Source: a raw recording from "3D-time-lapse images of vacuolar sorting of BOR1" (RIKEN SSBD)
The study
The authors follow the borate exporter BOR1 in Arabidopsis root epidermis after a change in boron supply, and ask whether adaptor complexes AP-3 and AP-4 take part in its trafficking.

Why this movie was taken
It is a wild-type control for matching series in ap3 and ap4 subunit mutants. A living 4-day-old seedling (normal AP complexes, bor1-1 background) expresses BOR1-GFP from the BOR1 promoter with its 5'UTR, which makes translation boron-dependent. It was grown on 0.5 µM boric acid and moved to 100 µM at time 0, before the first frame. Left: BOR1-GFP, grey. Right: same field, BOR1-GFP green and membrane/endocytosis dye magenta (FM4-64, inferred; staining time unknown). Single confocal plane, 23 °C; each panel 160 µm wide, 0.268 µm per pixel. Nine frames, nominally 3, 15, 30, 45, 60, 75, 90, 105 and 120 min; the 6th and 8th (75, 105 min) are black placeholders. Frames are separate refocused snapshots, not aligned, so position, tilt and focal plane can jump and puncta cannot be followed. GFP settings were constant; red laser power or gain was raised during the series, so magenta brightness is not comparable between frames. No bleach correction.

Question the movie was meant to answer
Do the location and level of BOR1-GFP in wild-type epidermal cells change after the shift to 100 µM boric acid, and if so when and where?

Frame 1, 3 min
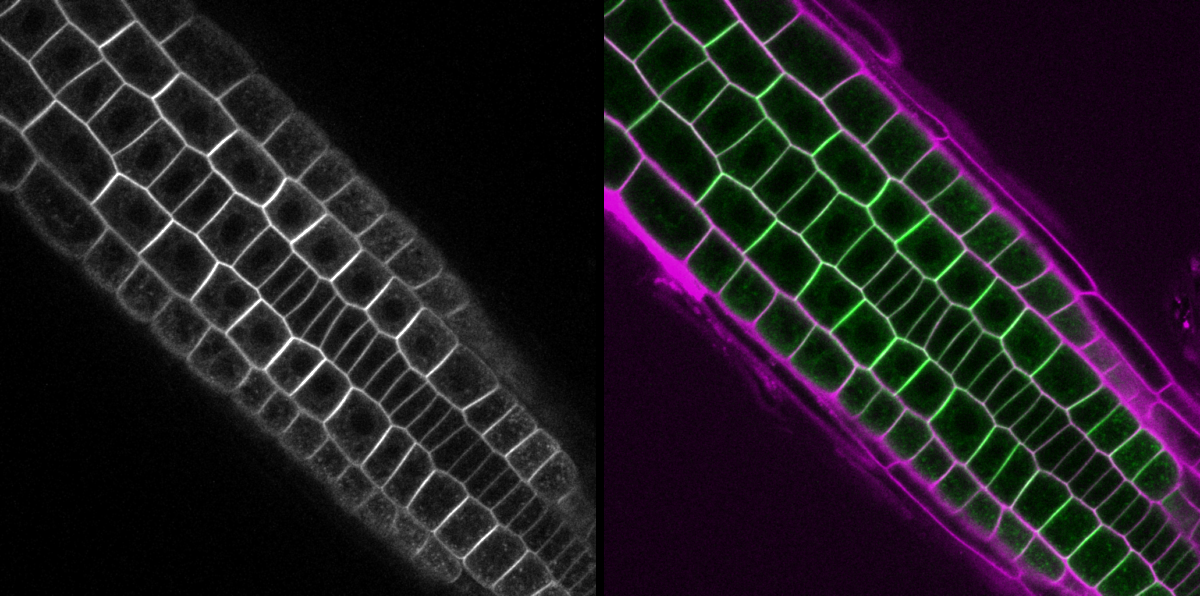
These are epidermal cell files of a growing *Arabidopsis* root, probably in the meristem, since the cells are short, have large dark nuclei and are flanked by dye-stained layers that look like root cap. The central files are probably epidermis seen face on: files of longer cells border a file of shorter, stacked ones, as non-hair and hair files do in the meristem (PMC4513926). BOR1 exports borate across the plasma membrane, helping scarce boron reach the growing tissues, where it crosslinks cell-wall pectin. Because excess boron is toxic, plants keep the exporter only while it is needed. In earlier work, high boron led to BOR1 ubiquitination, endocytosis and degradation in the vacuole, while the 5'UTR curbed new translation, though only at higher boron than degradation needs (PMC8136889). The experiment asks how this removal runs when AP-3 and AP-4, adaptors that sort cargo into vesicles inside the cell, are intact.

Three minutes after boron was raised, the cells still look boron-starved. BOR1-GFP lines the boundaries between cells and is strongest on transverse walls of the longer-celled files. The soil-facing edge of the flanking cells is the exception: the dye marks it about as strongly as their inner boundary, but BOR1-GFP there is less than half as bright. That fits the stele-ward polarity known for BOR1 (PMC8136889), although inner boundaries hold two neighbouring membranes and the outer edge only one from a BOR1-expressing cell. A weak haze fills the cytoplasm around the nuclei, with small puncta mainly in the flanking cells. These could be BOR1 being made, recycled or already internalised, so this frame is effectively the starting point.

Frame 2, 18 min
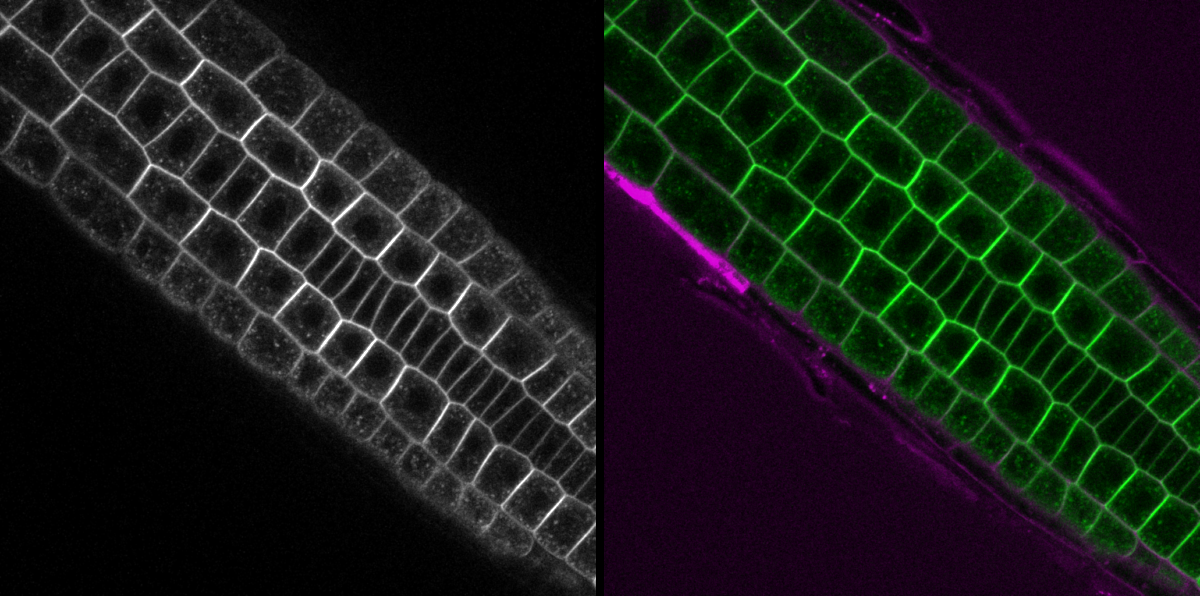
The cells now hold more BOR1 inside, while the plasma membrane has lost almost none. BOR1-GFP puncta have roughly doubled in the flanking cells and risen at least as steeply in the longer-celled files next to them, yet total BOR1-GFP in these cells is unchanged and the walls remain about as bright. The narrow stacked cells of the central file still have almost no puncta. This fits the start of boron-triggered endocytosis, with BOR1 probably passing through the trans-Golgi network/early endosome and perhaps on to multivesicular bodies. Newly made BOR1 in transit could look the same. The focal plane has shifted slightly, but puncta also appear in central files where the same walls and nuclei are in view, so refocusing is not the whole cause.

The dye does not show that these puncta are endocytic: it outlines boundaries more weakly here and marks few of them, and that dimming, rather than extra BOR1, makes the merge look greener. So far the exporter is being redistributed, with no clear loss.

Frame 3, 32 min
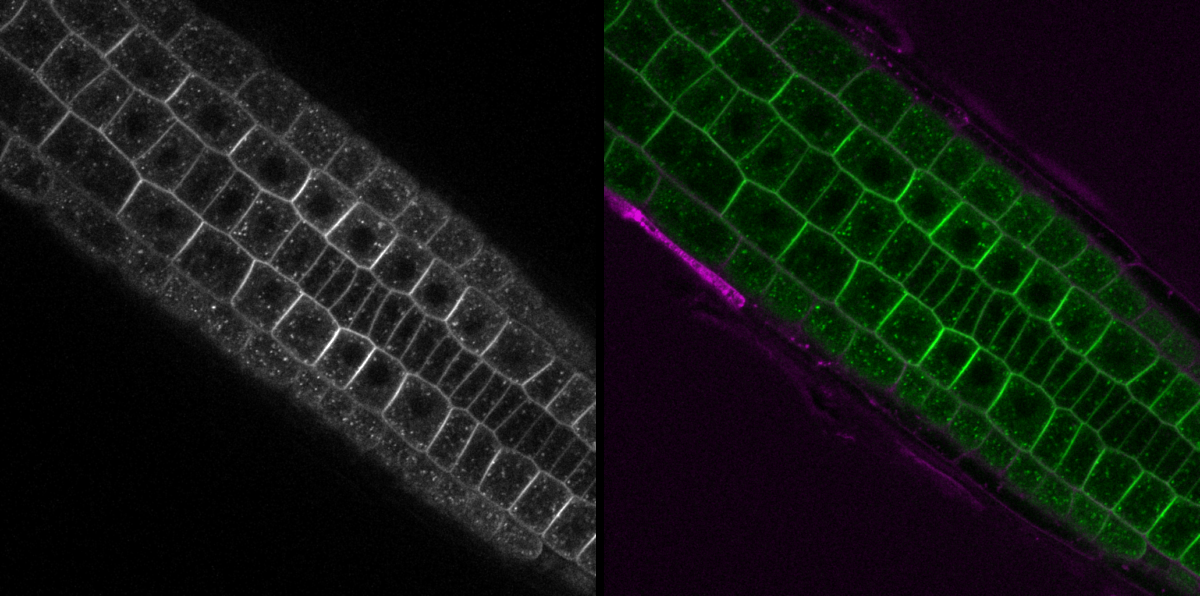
The cells are now moving BOR1 off the plasma membrane and into internal compartments in every file. BOR1-GFP has fallen by about a third to a half on most transverse walls of the flanking and central files since 18 min, while brighter, better-separated puncta fill the cytoplasm, some clustered near the cell edge. The narrow stacked cells of the central file now join in: almost free of puncta at 18 min, they hold about 5 per 100 µm². Their walls began dimmer, so they may simply have had less BOR1 to internalise, although a later response is possible. Bleaching could dim membranes but would not brighten puncta, and the same cells are in view, so this strengthens the endocytosis reading. A small focal shift may still exaggerate the wall loss in the flanking cells.

Many transverse walls of the longer-celled files remain bright, so removal is partial. Those membranes probably just started with more BOR1, although slower uptake is possible. The puncta are probably early endosomes or multivesicular bodies carrying ubiquitinated BOR1 toward the vacuole; they carry little obvious dye, so their identity is open. Total BOR1-GFP is down by about 15%, a first hint of loss that bleaching could also give. No vacuole is filled with GFP, but GFP survives poorly in plant vacuoles in light (PMC8136889), so that does not count against degradation.

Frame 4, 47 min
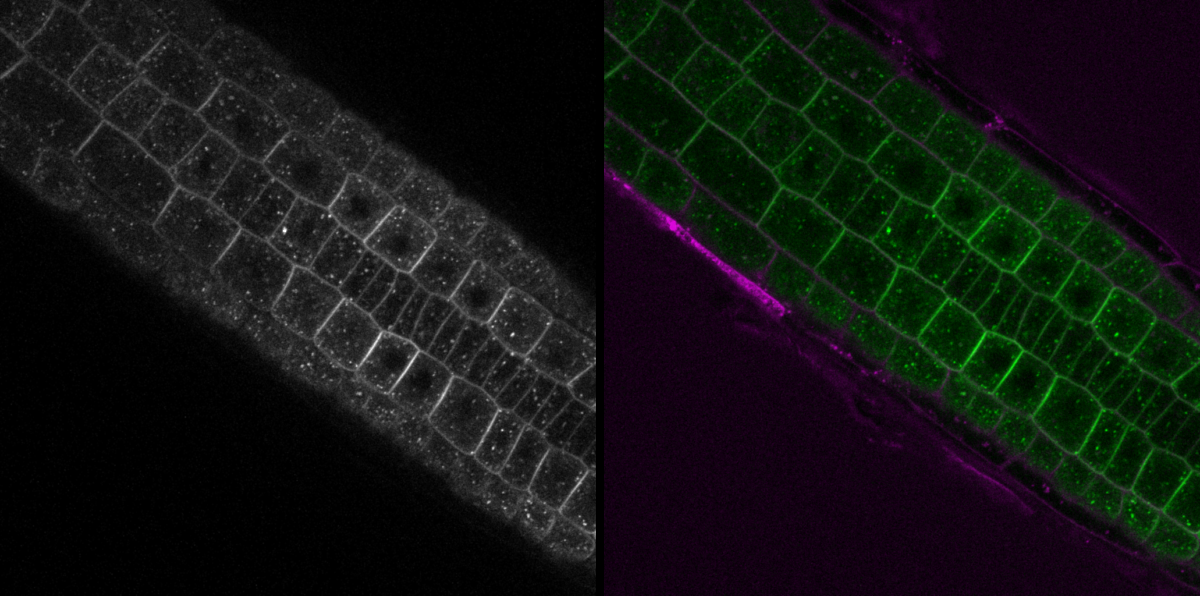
The cells keep clearing BOR1 from the plasma membrane. The transverse walls of the longer-celled files, still bright at 32 min, lose a further third to a half of their BOR1-GFP, which shows that they are not spared from uptake. A few neighbouring walls in one file stay about 1.6 times as bright as the next walls along, the same excess as at 32 min, so these cells hold more BOR1 but are losing it too.

The files have begun to differ inside. In the central file puncta are still slightly increasing, in the narrow stacked cells as well as the older ones, and some are now larger and brighter, as expected if endosomes fuse, cluster or mature into multivesicular bodies; that is a guess, since single puncta cannot be followed and carry little visible dye. In the flanking epidermis puncta have stopped gaining signal, so arrival from the depleting membrane may now be matched by onward delivery, though blurred walls there show that focus is poorer.

Total BOR1-GFP in these cells is now about a quarter below its 3 min level, so loss is accompanying the redistribution. Bleaching may add to it but cannot explain the brighter central puncta. No vacuole is visibly filled with GFP, so the destination is not shown.

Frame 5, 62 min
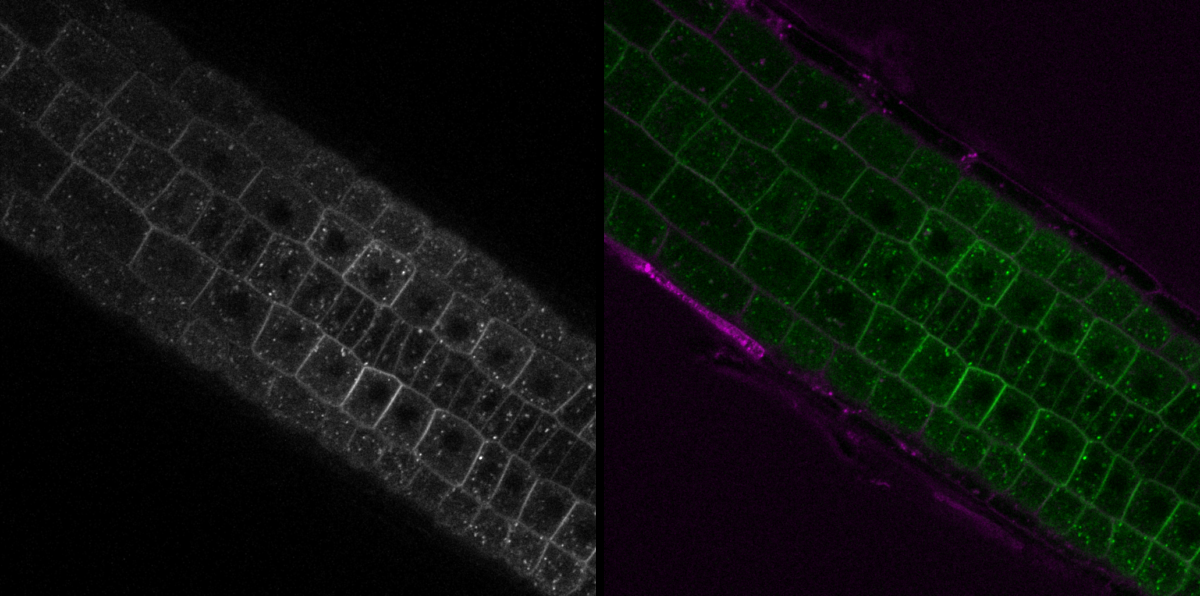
The cells are now losing BOR1 signal from their internal compartments as well as from the plasma membrane. BOR1-GFP is fainter at nearly all boundaries, puncta are weaker and fewer in the flanking epidermis and in the longer-celled file beside it on one side, and total signal is down by about 43% from 3 min, somewhat more in the older cells. That is expected if endosomes deliver BOR1 to the vacuole faster than uptake refills them, with little new BOR1 made. Bleaching or a focal shift could dim both pools, though, so this is weaker evidence than the earlier redistribution.

The cells differ in how much remains. The narrow stacked cells of the central file still hold about as many distinct puncta as at 47 min, and one cell in each of two longer-celled files keeps strongly marked membranes, including the neighbouring walls noted at 47 min. Their walls stay about 1.2 and 1.6 times as bright as those of neighbours, much as before, so they are losing BOR1 roughly in step. A larger starting amount explains that more simply than slower internalisation.

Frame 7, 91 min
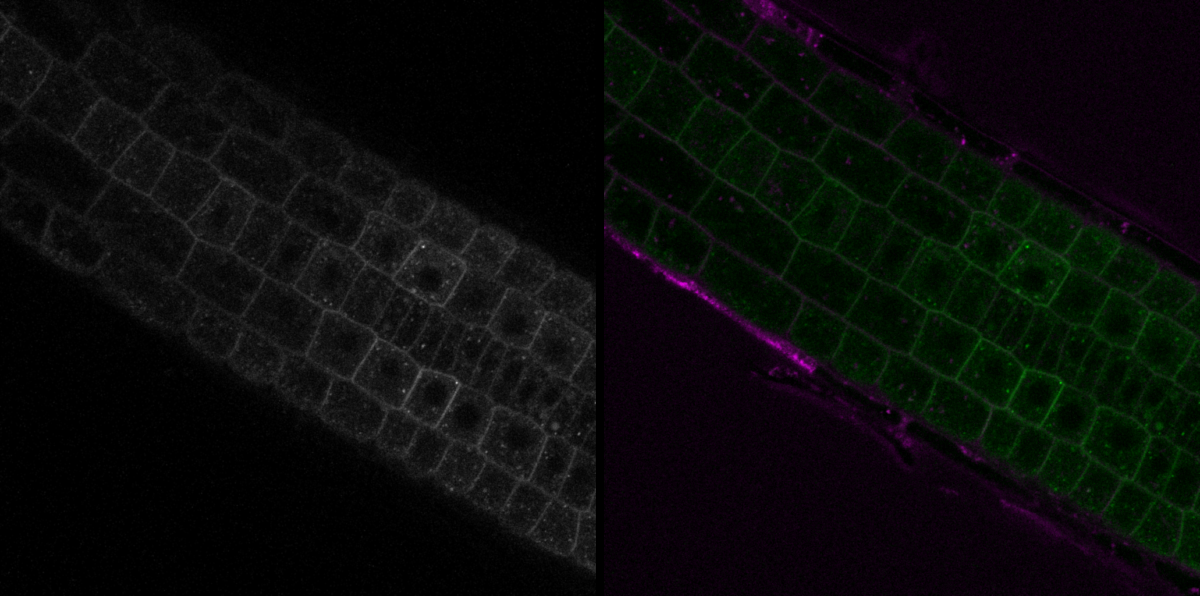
The cells have continued to lose the exporter and hold about a third of their 3 min BOR1-GFP. It has fallen at most boundaries and inside the cells; puncta in the flanking epidermis are few and faint, and those in the narrow stacked cells of the central file are fewer and less than half as bright as at 62 min, though several remain distinct. The flanking walls are in sharper focus, so defocus is an unlikely cause. Bleaching could dim everything, but in the flanking and central files puncta faded more than walls. This strengthens the 62 min reading: endosomes probably empty BOR1 into the vacuole while less arrives from the depleted membrane and little is newly made. One central-file cell shows a round, evenly filled GFP body about 2 µm across without dye, larger than the puncta, which could be a small vacuole or enlarged endosome; it is a single case.

The two strongly marked cells remain the brightest, with walls about 1.5 times as bright as their neighbours', but have dimmed along with them, so they are not exempt. Dye-positive spots inside the larger cells mostly lack BOR1-GFP. They probably mark endocytosed dye, though the raised red setting makes them easier to see, and they don't identify the BOR1 compartments.

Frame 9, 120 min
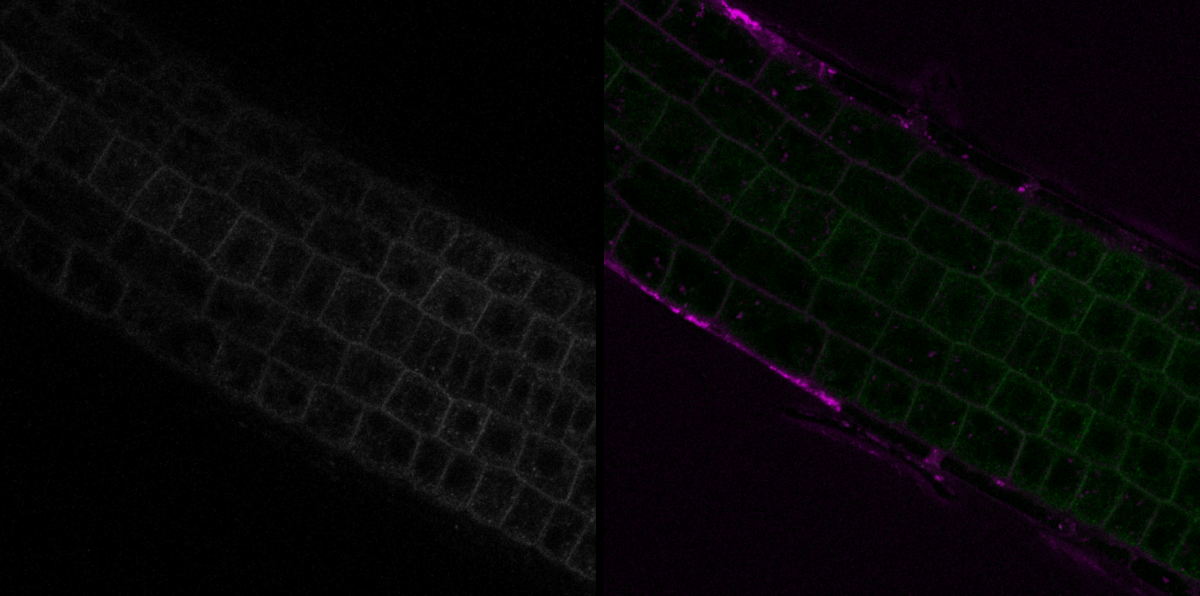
By two hours the cells have lost most of their visible BOR1-GFP: about 18% of the 3 min signal remains. Puncta are nearly gone from the flanking epidermis and sparse in the central files, leaving faint boundaries and a weak cytoplasmic haze. The dye still outlines sharp walls, so defocus is unlikely to explain the loss, and the older cells have lengthened by only about a tenth since 3 min, so dilution by growth explains little of it. The two strongly marked cells have faded greatly, but their walls are still about 1.5 times as bright as their neighbours'; they lost BOR1 nearly in parallel rather than catching up, which favours a larger starting amount. Somewhat more BOR1 remains in the shorter cells than in the longer ones, which are probably older, perhaps through greater synthesis or a higher starting level.

The overall order, more puncta, then membrane loss with brighter puncta, then loss of both, fits endocytosis followed by vacuolar degradation; the 5'UTR may limit replacement. Bleaching may deepen the decline but cannot explain the early brightening of puncta, and in earlier work a BOR1 that cannot be ubiquitinated stayed at the membrane for 120 min after the same shift (PMC8136889). Dye-positive spots persist largely without BOR1-GFP, so they still do not identify its route. This wild-type course is the baseline for the mutants; alone, it cannot show whether AP-3 or AP-4 is required.

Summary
BOR1 exports borate across the plasma membrane, which helps boron-starved root cells supply growing walls but becomes a liability when boron is plentiful. At 3 min BOR1-GFP lined the boundaries between cells, most strongly at transverse walls of the longer-celled files and weakly at the soil-facing edge, with little internal signal. By 18 min puncta had increased in most files while membranes and total signal were unchanged. By 32 min membranes had dimmed, puncta were brighter, and the narrow stacked cells of the central file had gained theirs. Total BOR1-GFP in the same cells was down about 15% at 32 min, 27% at 47, 43% at 62, 67% at 91 and 82% at 120 min, when only faint boundaries and haze remained.

The cells probably internalised BOR1 into endosomes and then degraded it in vacuoles. The 5'UTR may have limited replacement, though translational repression needs more boron than degradation does (PMC8136889). Earlier work supports ubiquitination and vacuolar delivery, but this movie shows neither directly. The puncta remain unidentified because they carried little visible dye.

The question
Yes: in wild-type epidermis BOR1-GFP changes location, then level. In the flanking cells, which are certainly epidermis, and the central files, probably epidermis seen face on, puncta rise between 3 and 18 min and signal moves from boundaries to puncta by 32 min. Flanking puncta level off by 47 min and fade from 62 min. Overall loss is detectable from 32 min and large by 62 min.

The movie answers clearly for redistribution, since bleaching cannot brighten puncta, and partly for loss, since bleaching was uncorrected and no unshifted control is shown. Sharp walls at 91 and 120 min make defocus an unlikely explanation for the late loss. The brightest walls are saturated at 3 and 18 min, so early loss there is underestimated, and the missing 75 and 105 min images leave timing coarse. The second wild-type root shows the same order. This movie alone cannot reveal an AP-3 or AP-4 requirement; in the companion ap3m-1 root, diffuse vacuole-like GFP bodies build up that are almost absent here, but that is one root.

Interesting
1. Single cells in two longer-celled files keep brighter membranes than their neighbours, about 1.2 to 1.6 times from 32 to 120 min, while fading nearly in parallel. They probably started with more BOR1, perhaps according to cell-cycle stage; slightly slower removal in one is possible. The excess is clear, its cause is not. Photoconvertible BOR1 with a cell-cycle reporter would separate removal rate from starting amount.

2. The narrow stacked cells of the central file gain distinct puncta between 18 and 32 min, after the other files. Their walls started dimmer, so they may have had less BOR1 to show, or they may respond later. Confidence is moderate because the focal plane shifts. Fixed-position z-stacks with a hair-cell file marker would test this.

3. Transverse walls are much brighter than most lengthwise boundaries at 3 min, chiefly in the longer-celled files, and the soil-facing edge is dim. The dim edge fits known stele-ward polarity; BOR1 may also be concentrated at transverse walls, or retained there after recent division. The pattern is clear, its meaning speculative, as each shared wall contains two membranes. Mosaic BOR1-GFP expression, a uniform membrane marker and lineage imaging could distinguish these.

